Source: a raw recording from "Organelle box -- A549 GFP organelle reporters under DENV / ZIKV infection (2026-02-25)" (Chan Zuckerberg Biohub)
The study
Live human lung adenocarcinoma A549 cells, each well carrying one GFP-tagged organelle marker, were imaged in 3D every 6 h on a spinning-disk confocal in two uninfected wells, one dengue-infected well and one Zika-infected well.

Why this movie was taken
It is one field of the uninfected control, well B2, in a collection made to compare organelle reporters with and without virus. Nobody chose it for what it shows. Left panel: GFP-tagged MAP1LC3B, a marker for autophagosomes, as a maximum projection that may not span the cells' whole depth; it is reduced in size and shown with gamma 0.7 at fixed contrast, so the brightest parts can saturate. Right panel: label-free phase of the same field, one plane, reconstructed from brightfield. Scale 0.352 µm per pixel. There are only 4 frames, at 0, 6, 12 and 18 h after the first; cells can move, divide or detach unseen between them. No bleaching, drift or focus correction was added. No nuclear, membrane or infection channel is shown. Fields of one well may overlap and are not independent replicates.

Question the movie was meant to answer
Without virus, how do the GFP-MAP1LC3B signal and the cells' number, shape and position compare across the four time points, if they change at all?

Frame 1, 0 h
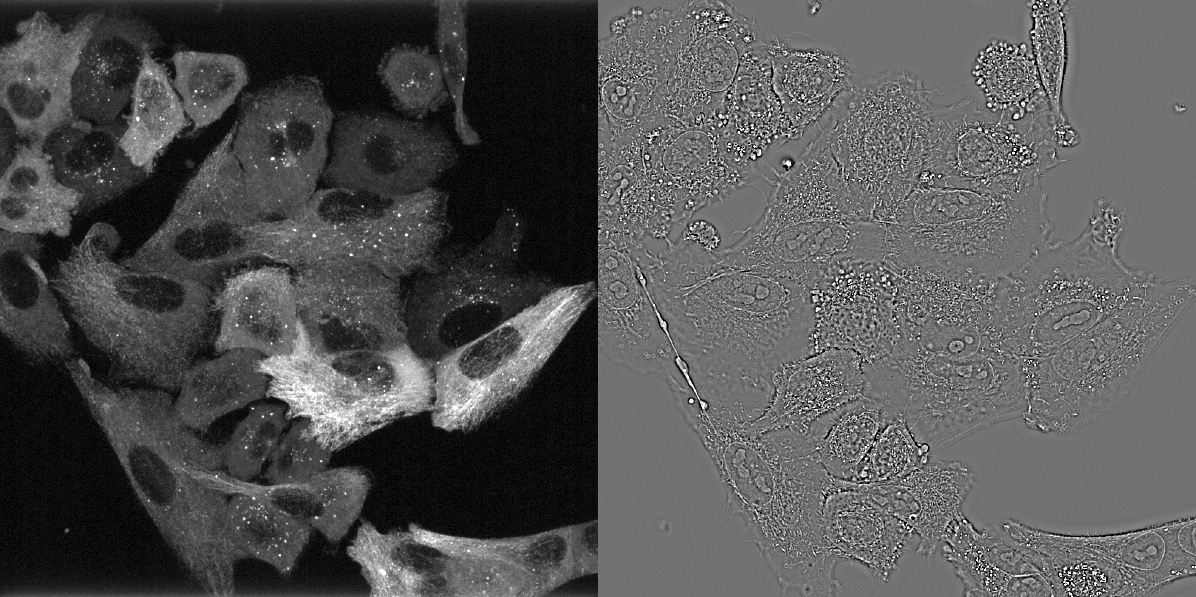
These A549 cells are running what looks like basal autophagy, with most of their GFP-MAP1LC3B still in the soluble or cytoskeletal pool. LC3B normally sits in the cytosol; when autophagy is engaged, it is joined to phosphatidylethanolamine on growing autophagosome membranes, then partly degraded after fusion with lysosomes. Diffuse haze therefore mainly reports unlipidated protein, and puncta probably report autophagosomes or later compartments, although GFP aggregates could look similar. Puncta show the balance of formation and clearance, not flux.

Most cells carry scattered puncta, from a few to dozens, and in one dim cell they cluster along the nuclear edge, where autophagosomes and lysosomes often gather. The brightest cells instead show fine filaments sweeping to their margins and across the nucleus. These are probably microtubules, which LC3B is known to bind, made conspicuous by high reporter levels. Neighbours differ widely in brightness, so expression is uneven, and the nuclei largely exclude the reporter.

The layer is probably already proliferating: below the bright cells, two small cells with small nuclei lie side by side, each with a GFP-bright spot facing the other across their shared border, as daughters joined by a midbody would. Phase shows mostly flat, spread cells with clear nucleoli covering about three quarters of the field, some packed with granules, plus a rounded, knobbly cell near the upper edge that may be stressed or poorly attached. Without virus, the series asks how much this baseline drifts over 18 h.

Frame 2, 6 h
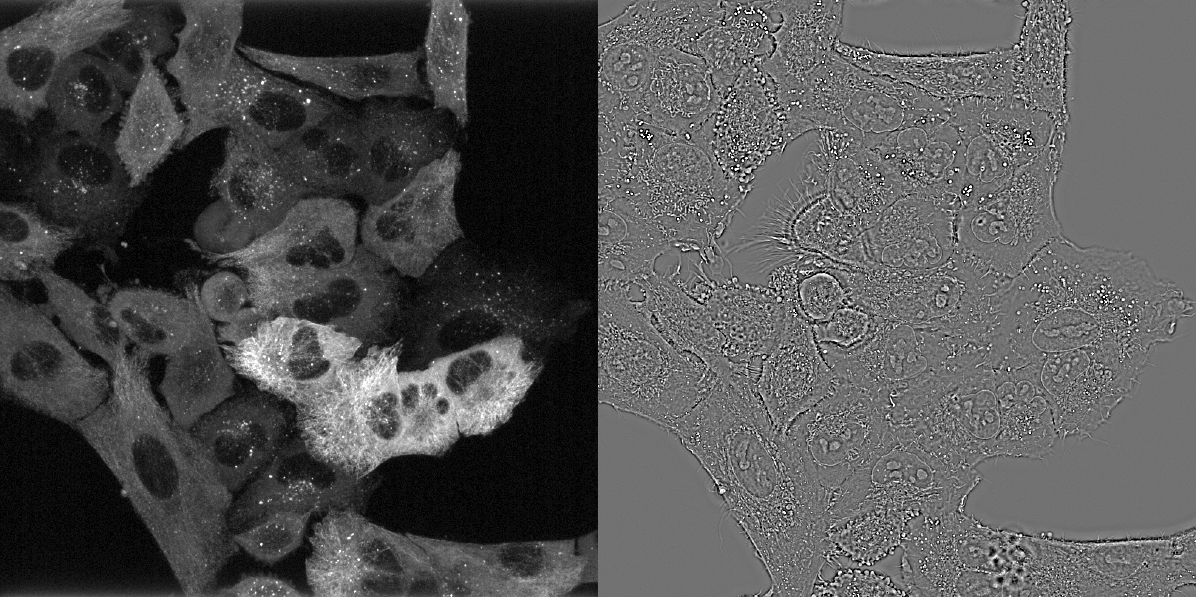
These uninfected A549 cells keep rearranging and dividing, with no general shift of GFP-MAP1LC3B into puncta. Where two very bright cells stood, a joined patch now holds about four nuclear regions. Both cells probably divided and passed on their high reporter level, though a bright neighbour could have moved in. One region has three small nuclear voids around a radial centre; in phase they carry a scalloped, envelope-like border and at least one encloses a nucleolus-like body, so they are nuclear rather than vacuoles. They may be lobes of one nucleus folded around the centrosome, or separate micronuclei from faulty segregation, which no DNA marker can separate. Other nuclei nearby are lobed too.

Beside the central gap, a rounded cell trailing retraction fibres has smooth GFP, no clear nuclear void and a thin dark bar, so it is probably in mitosis. Two smaller rounded cells touch below it and may be dividing or pulling back.

The filaments now fan to the patch's margins rather than lying parallel, as microtubules would when elongated cells become compact. The dim neighbour spreads a broad lamella into open space. Puncta hold nearly the same density as at the start, clustering beside the nucleus in some cells, so basal autophagosome pools look maintained; flux remains unknown. An elongated cell now stretches across the knobbly cell's place, so that cell may have spread out rather than died.

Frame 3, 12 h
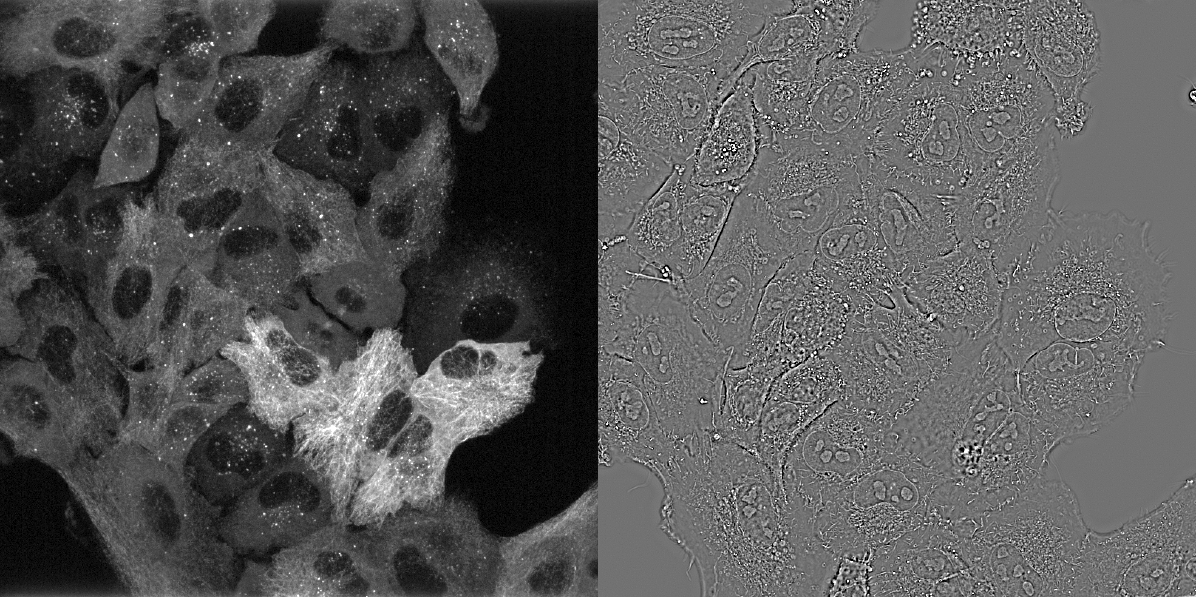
The uninfected A549 cells are filling their layer by spreading, moving and dividing, while GFP-MAP1LC3B keeps its mixed pattern. The gap among the central cells has closed, and flat cells occupy the sites of the rounded ones. That favours rounding for division or a temporary retraction over death, though identities are uncertain.

Above the bright patch, two matched cells with small, compact nuclei face each other across a narrow cleft. Each carries a GFP spot, about twice as bright as its cytoplasm, facing its partner, as microtubule bundles beside a midbody would. They are probably daughters fresh from cytokinesis; their smooth signal has fewer than half as many distinct puncta per area as the field, fitting a mostly unlipidated pool.

In the bright patch, the three small nuclear voids are no longer distinct, and two smoother nuclei lie side by side, so lobes or fragments may have merged or unfolded. The rightmost cell seems to have a small accessory void, but in phase one continuous envelope encloses both parts with a sharp fold between them. This is therefore probably an indented nucleus, not a separate micronucleus. Its neighbours' filaments run longer as the patch loosens, probably microtubules re-extending as the cells respread. Elsewhere puncta remain scattered or juxtanuclear; their density is slightly higher than before, too small a change in one field to show that autophagosome pools have grown.

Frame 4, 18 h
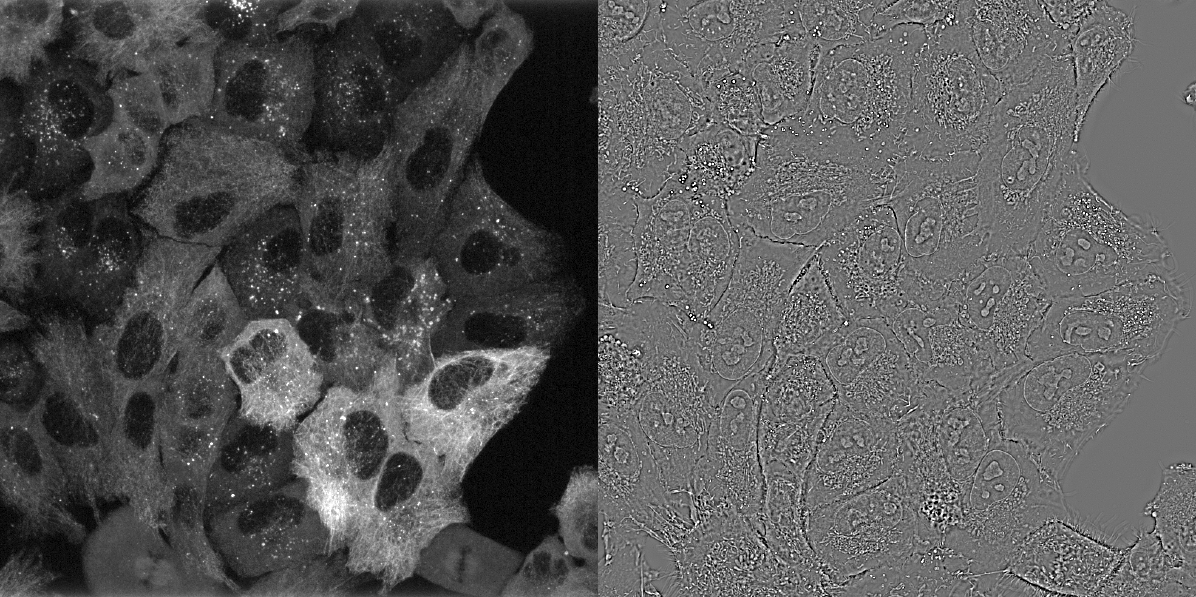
The uninfected A549 cells are still proliferating and closing the layer: the lower-left gap has nearly filled, while the right side stays open. Two smooth cells at the lower margin are in mitosis, probably around metaphase. In one, a dark bar of chromosomes lies between two GFP-rich lobes; in the other, a rounder cell beside the former lower-left gap, dark patches flank a paired bright core. In both, the bright zones exceed the cytoplasm by about 40%, as expected if GFP-MAP1LC3B binds spindle microtubules. Distinct puncta are almost absent from both, as is known for dividing cells, where autophagosome synthesis is repressed [PMC7138195]. Two equally dim cells now share the open-edge territory of one, which probably divided.

At the site of the presumed daughters, spread cells have larger nuclei and many coarse puncta. If these are the daughters, they have probably rebuilt an autophagosome pool after mitosis.

In the bright patch, the paired nuclei are larger and rounder, as expected in interphase, while the rightmost nucleus remains creased or lobed. These cells carry about twice the density of distinct puncta they had 6 h earlier and a slightly weaker overall signal, perhaps from more lipidated LC3, slower clearance or a focus change. Across the field, puncta density is also moderately higher, about 20 against 17 per 1000 µm². Cells still differ widely, so this untreated baseline shows a modest, uneven drift; flux remains unmeasured.

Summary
A549 cells keep most GFP-MAP1LC3B in a diffuse or filament-associated pool, while a smaller share sits in puncta, probably autophagosomes or later compartments. LC3 is known to be lipidated on growing autophagosomes and partly degraded after they fuse with lysosomes, so puncta reflect formation minus clearance. At 0 h, mostly flat cells covered about three quarters of the field, with uneven reporter levels, scattered or juxtanuclear puncta, filaments (probably microtubules) clearest in the brightest cells, and one pair that looked newly divided. By 6 h, the bright patch held about four nuclear regions, and a rounded cell with a dark bar was probably in mitosis. By 12 h, cells had closed the central gap, and a second matched pair was probably newly divided. By 18 h, cells covered about 92% of the field, two were in mitosis with GFP-rich spindles, and puncta were denser. Spreading, migration and division therefore accompanied a persistent basal puncta pool. Every link between frames remains an inference.

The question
The movie answers partly. Without virus, the cells clearly did not stay fixed: nuclei rose from about 30 to about 44 by eye, and cells changed shape and neighbours and covered most open ground except along the right side. Mitotic figures show that division contributed, but cells entering the field could too. GFP-MAP1LC3B kept its mixed diffuse, filamentous and punctate pattern in all four frames, with strong differences between cells. Distinct puncta became denser, roughly 14, 14, 17 and 20 per 1000 µm² of cell area, a rise of about half that was stronger in some cells than others. Two other uninfected fields showed no such rise, so it is probably local rather than a general effect of time in culture. It depends on the detection threshold, being small for the brightest puncta, and focus and cell thickness may contribute; autophagic flux was not measured.

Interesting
1. Filaments are clearest in the brightest cells but also run through dimmer ones, and in mitosis GFP is about 40% brighter beside the chromosomes than in the cytoplasm. LC3B, a known microtubule-binding protein [PMC2843706], probably coats interphase and spindle microtubules; moderately confident. Since excess reporter may mask puncta, tubulin co-imaging, nocodazole and a lipidation-defective G120A reporter would test this.

2. Nuclei in the bright patch went from small, apparently separate voids (6 h) to a seeming accessory void (12 h) and a creased or lobed nucleus (18 h). Phase shows nucleus-like borders around the voids and one folded envelope at 12 h, so lobed nuclei indented by the cytoskeleton are more likely than vacuoles, with missegregation still possible at 6 h; low to moderate confidence. Frequent imaging with H2B and lamin markers would distinguish these.

3. The two mitotic cells at 18 h had almost no distinct puncta and the presumed daughters at 12 h had few, whereas spread cells at the daughters' site had near the field's average at 18 h. This fits known repression of autophagosome synthesis in mitosis and its return afterwards [PMC7138195], but other work finds active flux in mitosis despite fewer puncta [PMC5129964]; moderate confidence for the mitotic cells, lower for the daughters because identities are uncertain. Lineage tracking with a cell-cycle reporter and an early marker such as ATG13 or WIPI2 would show when formation resumes.

